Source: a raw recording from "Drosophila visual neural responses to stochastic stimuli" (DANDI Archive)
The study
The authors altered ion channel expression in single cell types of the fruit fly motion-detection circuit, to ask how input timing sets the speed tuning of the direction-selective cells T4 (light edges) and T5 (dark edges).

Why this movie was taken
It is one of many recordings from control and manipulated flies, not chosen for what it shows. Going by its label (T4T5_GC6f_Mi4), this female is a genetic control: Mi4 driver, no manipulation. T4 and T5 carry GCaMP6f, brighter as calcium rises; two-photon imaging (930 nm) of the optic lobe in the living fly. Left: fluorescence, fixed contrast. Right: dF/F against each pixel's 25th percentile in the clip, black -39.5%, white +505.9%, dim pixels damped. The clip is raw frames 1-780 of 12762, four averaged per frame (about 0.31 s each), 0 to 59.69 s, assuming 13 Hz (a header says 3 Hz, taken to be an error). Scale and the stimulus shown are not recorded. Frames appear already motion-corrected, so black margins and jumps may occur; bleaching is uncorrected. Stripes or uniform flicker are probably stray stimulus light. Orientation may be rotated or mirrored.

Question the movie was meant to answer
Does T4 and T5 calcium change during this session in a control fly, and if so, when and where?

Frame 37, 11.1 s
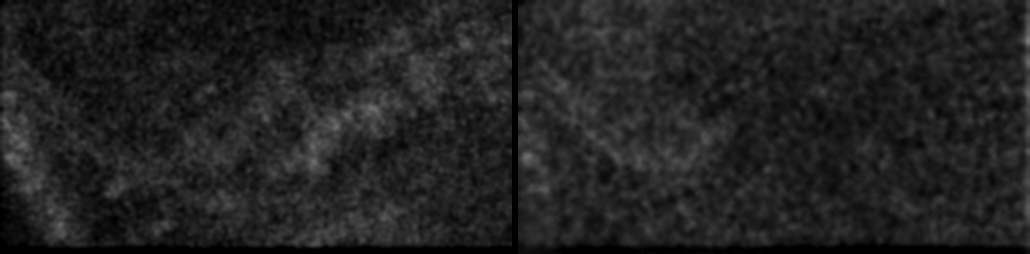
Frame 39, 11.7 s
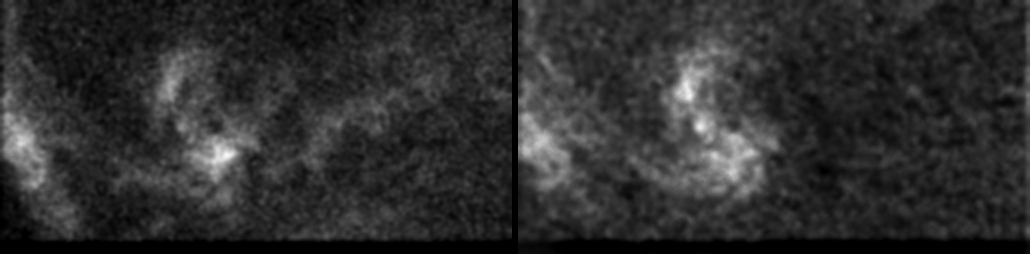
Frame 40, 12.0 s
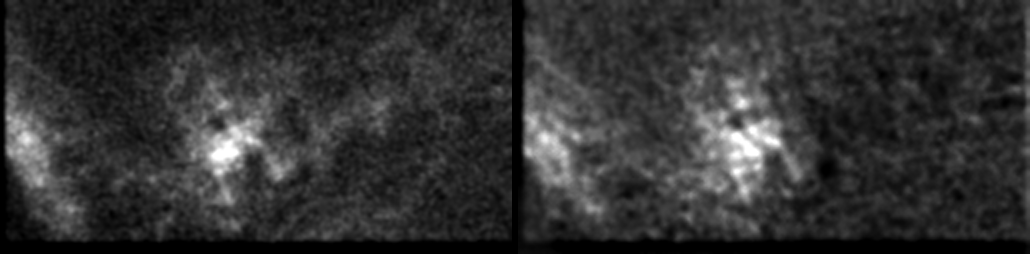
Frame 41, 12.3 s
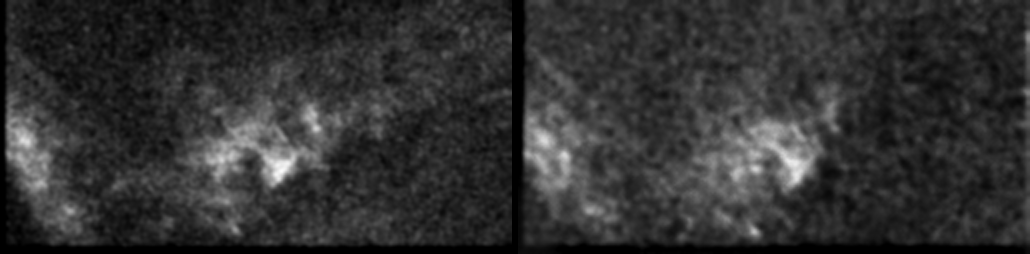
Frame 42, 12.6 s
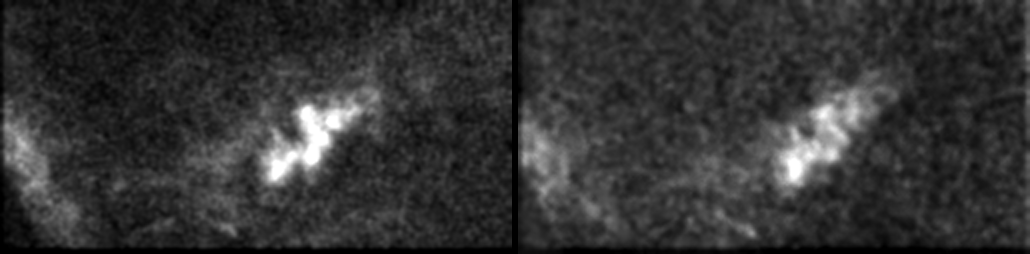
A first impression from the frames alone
Calcium comes late in the light change for one sweep direction and early for the other. Using times in the notes: in the first two responses calcium starts about 2 s and 1.6 s after the light begins to change. In the third and fourth it starts at, or 0.5-0.7 s before, the detectable change. Inference: if stray light measures how much of the screen an edge has covered, cells viewing a region nearer one side would respond late to edges from the far side and early to edges from the near side. That would be evidence for edge reversal independent of the spatial order of activity. It would also place the receptive fields off the screen centre. Ramp onsets are gradual and noisy, and stray light need not be uniform across the screen.

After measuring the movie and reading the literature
Late or early calcium suggests edges swept back
In one control fly's motion-detecting cells, calcium rises two seconds or more after the screen starts to change for two sweeps and near the start of the change for the next two, as expected if an edge crosses the screen one way and then back, but this lag to the light was not clear in most other flies.

The test that would settle this, the stimulus log, is not stored, and the lag to stray light was not clear in any of five other movies; in the one with a usable light trace, 15982699, it was absent.

T4 and T5 cells fire when an edge passes the small part of the world each one views. A cell reached late when an edge crosses the screen should be reached early when it returns. The first reader proposed that stray screen light shows this.

In the main fly the pattern is there in 4 of 4 responses. Stray light changes begin near 8, 21, 34 and 46 s. Calcium first appears at 11.2, 23.2, 33.7 and 46.0 s: over two seconds after light onset in the first two, near onset in the last two. The calcium centroid is 2.6 and 1.9 s after the light midpoint, then 1.3 and 1.2 s before it; another light estimate keeps the signs but shrinks them to +1.5, +0.7, -1.0 and -0.9 s. A corner outside the tissue also keeps the signs. Calcium does not demonstrably precede the light, as onset estimates differ by up to 1.5 s between places.

A stronger test ignores light. Block peak times in opposite sweeps correlate at -0.90 and -0.95, with a nearly constant sum, and coarse blocks agree. Same-direction sweeps repeat 12.3 s apart, but the second and third are 10.7 s apart. Reversing edges predict this; a full-field ramp does not.

In 3 of 5 other movies, folding at 12.4 s puts calcium later in sweeps 1-2 than in 3-4. Block reversal there is mixed: rho -0.63 and -0.36, -0.86, and -0.45 (not significant). The other two movies were differently timed and do not show the lag in noisy fits.

Four-frame averaging blurs 0.31 s and smoothing is spatial, so neither can make a 2 s shift or reverse the order; display clipping is confined to dark pixels, and the corner was read from its upper quantiles. The 60 s excerpt gives one pass per condition, so trial variation is unknown.

I conclude that edges reversed in this fly (92%, inferred) and that the cells view a region beyond the middle of the first path (60%, untested). Lag and spatial order are two readings of one geometry.

This is ordinary. PMC8769539 already turns edge responses into receptive-field centres with delay correction, and PMC13211874 opens recordings with such edges. The source paper could not be opened. All that is left is stray light as a rough clock, which worked in one movie of six.

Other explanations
1. Full-field luminance ramps with variable latency: about 3%. For: light rises over 4-5 s. Against: latency would have to reverse block by block with a constant sum.
2. Calcium leaking into the light trace makes the lag: about 5% for the sign in this fly. For: leakage is real and lag size changes with the light estimate (+2.57 in a check, +1.5). Against: the corner outside tissue gives the same signs, and the 10.7 s gap needs no light.
3. Non-uniform stray light shifts the light midpoint: likely contributes to the size (about 40%). For: disagreement between places and failure in 15982699. Against as a sole cause: calcium times themselves shift.
4. Edges along unrelated axes: about 4%. Against: rho -0.90 and -0.95 in this fly.
5. Subtypes with different latency, same edge direction: about 1%. Against: spatial order reverses.

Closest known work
Nearest: PMC8769539 (opened): T4/T5 GCaMP6f with ON and OFF edges in eight directions; receptive-field centres found by back-projecting response traces, with a 9.6 degree correction for delay. Same: response time in a sweep gives position, so opposite sweeps give complementary times. Differs: logged stimulus, single-terminal ROIs, no stray light as clock. What is left as new: only the use of stray light as a rough clock, which failed in 15982699.
PMC13211874 (opened): T4/T5 recordings always begin with ON and OFF edges in four directions at 20 deg/s; another lab, no light-lag analysis seen.
PMC8371135 (opened): passages read map receptive fields on a 60 x 60 degree screen with bars and noise; some cells may lie outside the screen.
PMC5047565 (opened): T4/T5 lobula plate maps to motion directions, no edge timing.
No paper on stray light as a stimulus clock was found (titles and abstracts only).

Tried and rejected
A low-trimmed mean of all blocks as light overshot during calcium waves. Mirror symmetry of the light ramps was rejected as evidence because leaked calcium makes the same shape. Automatic light midpoints in other movies were distorted by calcium and lost frames; a retest with quiet blocks improved 15982699, where the lag then was absent, but not 15983191. In a check three-movie lags also disagreed with the reading: 15983061 +0.40, -1.28, +0.82, -1.54 s; 15982699 +1.57, -0.45, -0.08, +0.67 s; 15983191 +0.64, +0.22, -0.93, -1.60 s. A calcium lead over light onset in responses 3-4 was looked for and not found within error.

